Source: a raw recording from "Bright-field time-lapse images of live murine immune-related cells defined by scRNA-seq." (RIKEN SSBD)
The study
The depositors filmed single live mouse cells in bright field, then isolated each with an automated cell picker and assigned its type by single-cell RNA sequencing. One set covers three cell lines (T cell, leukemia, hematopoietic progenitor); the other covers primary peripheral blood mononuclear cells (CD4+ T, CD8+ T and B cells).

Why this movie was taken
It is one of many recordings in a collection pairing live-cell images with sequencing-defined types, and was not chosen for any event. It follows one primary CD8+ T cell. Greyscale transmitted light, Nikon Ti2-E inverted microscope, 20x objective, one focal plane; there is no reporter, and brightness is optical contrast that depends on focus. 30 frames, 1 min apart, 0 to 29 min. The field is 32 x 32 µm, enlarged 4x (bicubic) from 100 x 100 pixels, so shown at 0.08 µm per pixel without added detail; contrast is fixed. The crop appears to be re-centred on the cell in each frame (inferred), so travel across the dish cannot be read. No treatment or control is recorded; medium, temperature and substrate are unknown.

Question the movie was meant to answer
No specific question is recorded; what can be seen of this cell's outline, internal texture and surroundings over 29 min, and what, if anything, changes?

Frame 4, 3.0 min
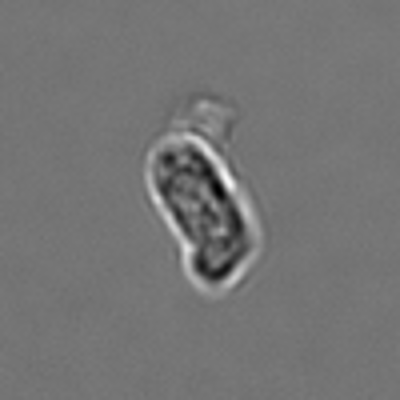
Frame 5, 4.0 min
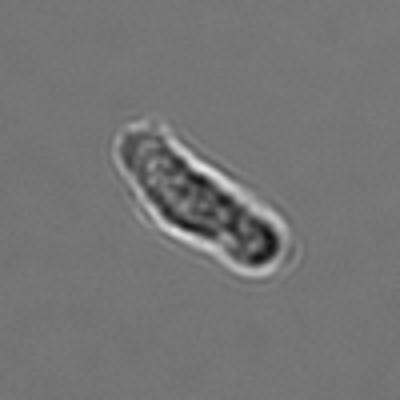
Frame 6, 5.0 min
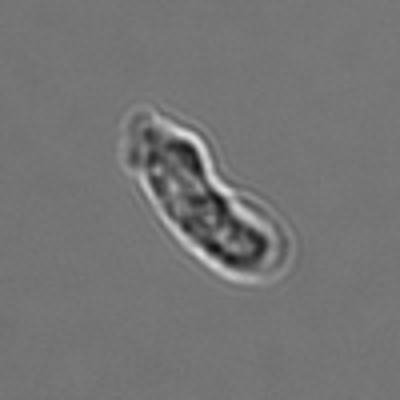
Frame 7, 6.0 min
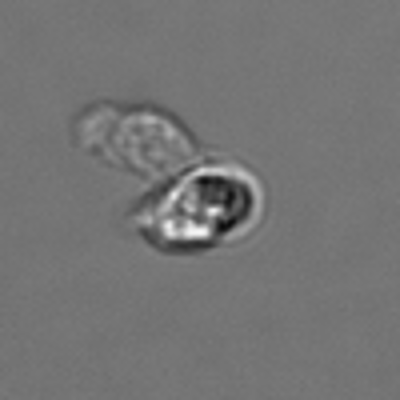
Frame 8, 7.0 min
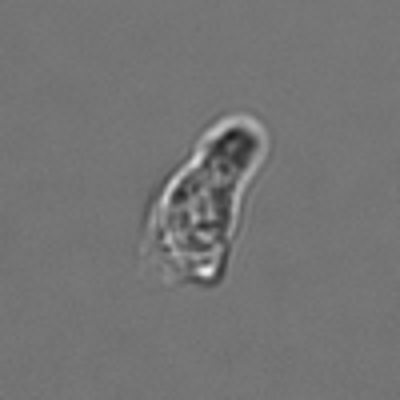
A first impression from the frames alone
Two bodies at 6 min: an extreme fold or a swap to another cell. Seen: the pale oval has its own closed thin outline, nucleus-like mottling and a lobe at its far end pointing along the front direction of 5 min. The thick body has a separate rounded end. By 7 min one body remains with a very different axis. The crop is centred on the thick body alone, not on the pair, so the re-centring ignored the pale part. Inference: either one cell lifted and folded its front, or the cell followed up to 5 min is the pale one and tracking moved to another cell. The first would be a dramatic deformation. The second would undermine the link between this film and one sequenced cell. The empty field at 5 and 7 min favours one cell, but the apparently separate internal textures favour two, so I regard it as open.

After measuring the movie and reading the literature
One crawling T cell turning, probably not two
At 6 minutes this crawling mouse T cell briefly looks like two bodies, but lining up the background texture suggests that it is one cell giving up its old front and pushing out a new one in another direction.

The tests that would settle this (uncropped field, tracking coordinates, z-stack, labels, faster sampling) are not available. What follows rests on one event, in 1 of 30 frames.

At 6 min a pale, mottled lobe lies beside a thick, strongly refracting body, with a single body one minute before and after. The lobe is about 42% of the outline. No other of 180 frames in six movies exceeds 25%, so the frame is exceptional in degree.

The re-centred crop seemed to hide position, but the background carries a faint fixed texture. It registers in 29 of 29 consecutive pairs, and 6 of 6 multi-frame registrations match the chained shifts. The crop moved 3.2 and 4.2 um around the event, without a jump. In these coordinates the thick body's rounded end lies on the rear half of the 5 min cell and the pale lobe mostly (62%) on its front. At 7 min the cell reaches downward from the same rear place, and the pale site is empty though fully in view.

A true second cell serves as control. In B-cell movie plate5_8 a neighbour is visible in six frames, has contrast like the central cell, and doubles the outline. Here total outline stays within the single-cell range, but this is weak evidence: the thick part alone matches this cell when rounded, and the lobe nearly matches a B cell. Speed argues more strongly. A swap needs entry of at least 16.6 um and a visitor at least 18.6 um in one minute, against a maximum of 15.8 um in 174 crop steps; leaving, at 11.2 um or more, would be possible. A cell drifting through the focal range is not bounded by this.

The best explanation is a turn, with the old front withdrawn as a thick new one forms: one cell about 85%, this sequence about 65%. Retraction of 11.0 um is the largest of 29 steps, nearly equalled by 10.9. A passing cell keeps about 8%, a shed fragment 4%, a swap 3%. A lifted or folded front cannot be told from a thin one in a single plane.

Smaller pale lobes occur in 4 of 4 crawling CD8+ cells and 0 of 2 round cells, which fits lobes of crawling cells but not a CD8-specific trait. Replacing one front by another is known in Dictyostelium and neutrophil-like cells, and thin pseudopods accompany turning. No source paper was found. Cause and mechanism are untested. The practical result is that this minute gives little reason to doubt that the film follows one cell; the later picking and sequencing link was not tested.

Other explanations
1. Passing second cell, track unaffected (about 8%). For: oval, mottled, cell-sized pale body; unmatched lobe size. Against: wholly outside the frame-6 field it would have had to come at least 18.6 um in one minute; the largest of 174 crop steps in six movies is 15.8 um. Leaving needs at least 11.2 um, which is within that range, so exit alone is not excluded. The one real visitor (plate5_8) is visible in 6 frames, has contrast SD 43 against 46, and doubles the outline, 66 to 120-131 um2. Arrival and departure by floating through the focal range is not bounded by these figures; fine detail in the lobe argues against it but does not exclude it.
2. Swap: pale lobe is the cell of 0-5 min, thick body is new (about 3%). For: axis change, separate textures. Against: needs entry of at least 16.6 um and exit of at least 11.2 um in successive minutes, with the newcomer on the old cell's rear (66% of its site within the frame-6 cell). Crop steps are a proxy for cell speed, and 16.6 exceeds 15.8 only slightly.
3. Fragment shed (about 4%). Against: no free object in frames 8-11; it could have detached and floated away.
4. Front lifted or folded over (about 15%, within the 85%). Bright interior with dark rim fits another focus height; thinness fits too. Not separable in one plane.
5. Data handling (<1%). The crop is one focal plane with no averaging; bicubic enlargement adds no detail and cannot make a lobe. Background registers normally through frames 6-8. Projection of a 3D shape into one plane, defocus and 1-min sampling could, however, make one cell look like two; that is part of the preferred reading.

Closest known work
NEAREST, PMC2668753 (passages read): Dictyostelium pseudopods arise by splitting or de novo; about 10% of splits are Y-shaped with one arm retracting; in most the body flows into the new pseudopod and the old one merges with it. Same: old front given up for a new one, changing direction. Differs: organism. Left as new: only a possible single label-free example in a sequencing-typed mouse CD8+ T cell.
PMC10150694 (passages read): HL60 neutrophil-like fronts split by an obstacle compete, one retracts. Differs: imposed channel obstacle, cell type.
PMC5614560 (passages read): thin lamellar pseudopods of HL-60 cells, associated with turning; similar planar protrusions by SEM on Jurkat T cells. Differs: lattice light sheet, cell type.
PMC7265309 (passages read): dendritic cells retract competing protrusions through microtubules, Lfc and myosin. Differs: cell type; mechanism untested here.
PMC2928276 (passages read): T cells with multiple lamellipodia after TCR activation. Differs: stimulated, no stable uropod.
PMC2808253 (abstract only): T-cell polarity depends on microtubules.

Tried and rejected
A first automatic lobe detector failed its positive control (4.9 um2 in frame 7) and was replaced by one that uses only the largest high-contrast core (60.3 um2). Summed absolute contrast was not used as mass because it depends on focus. Outline area was kept only as weak evidence, since pale and thick parts are each near the size of a small whole cell. My earlier statement that recurrence elsewhere matches this event was narrowed: smaller lobes recur, this size does not. Travel, said in the record to be unreadable, can be read relative to the background texture, but dish and camera motion are not separable.

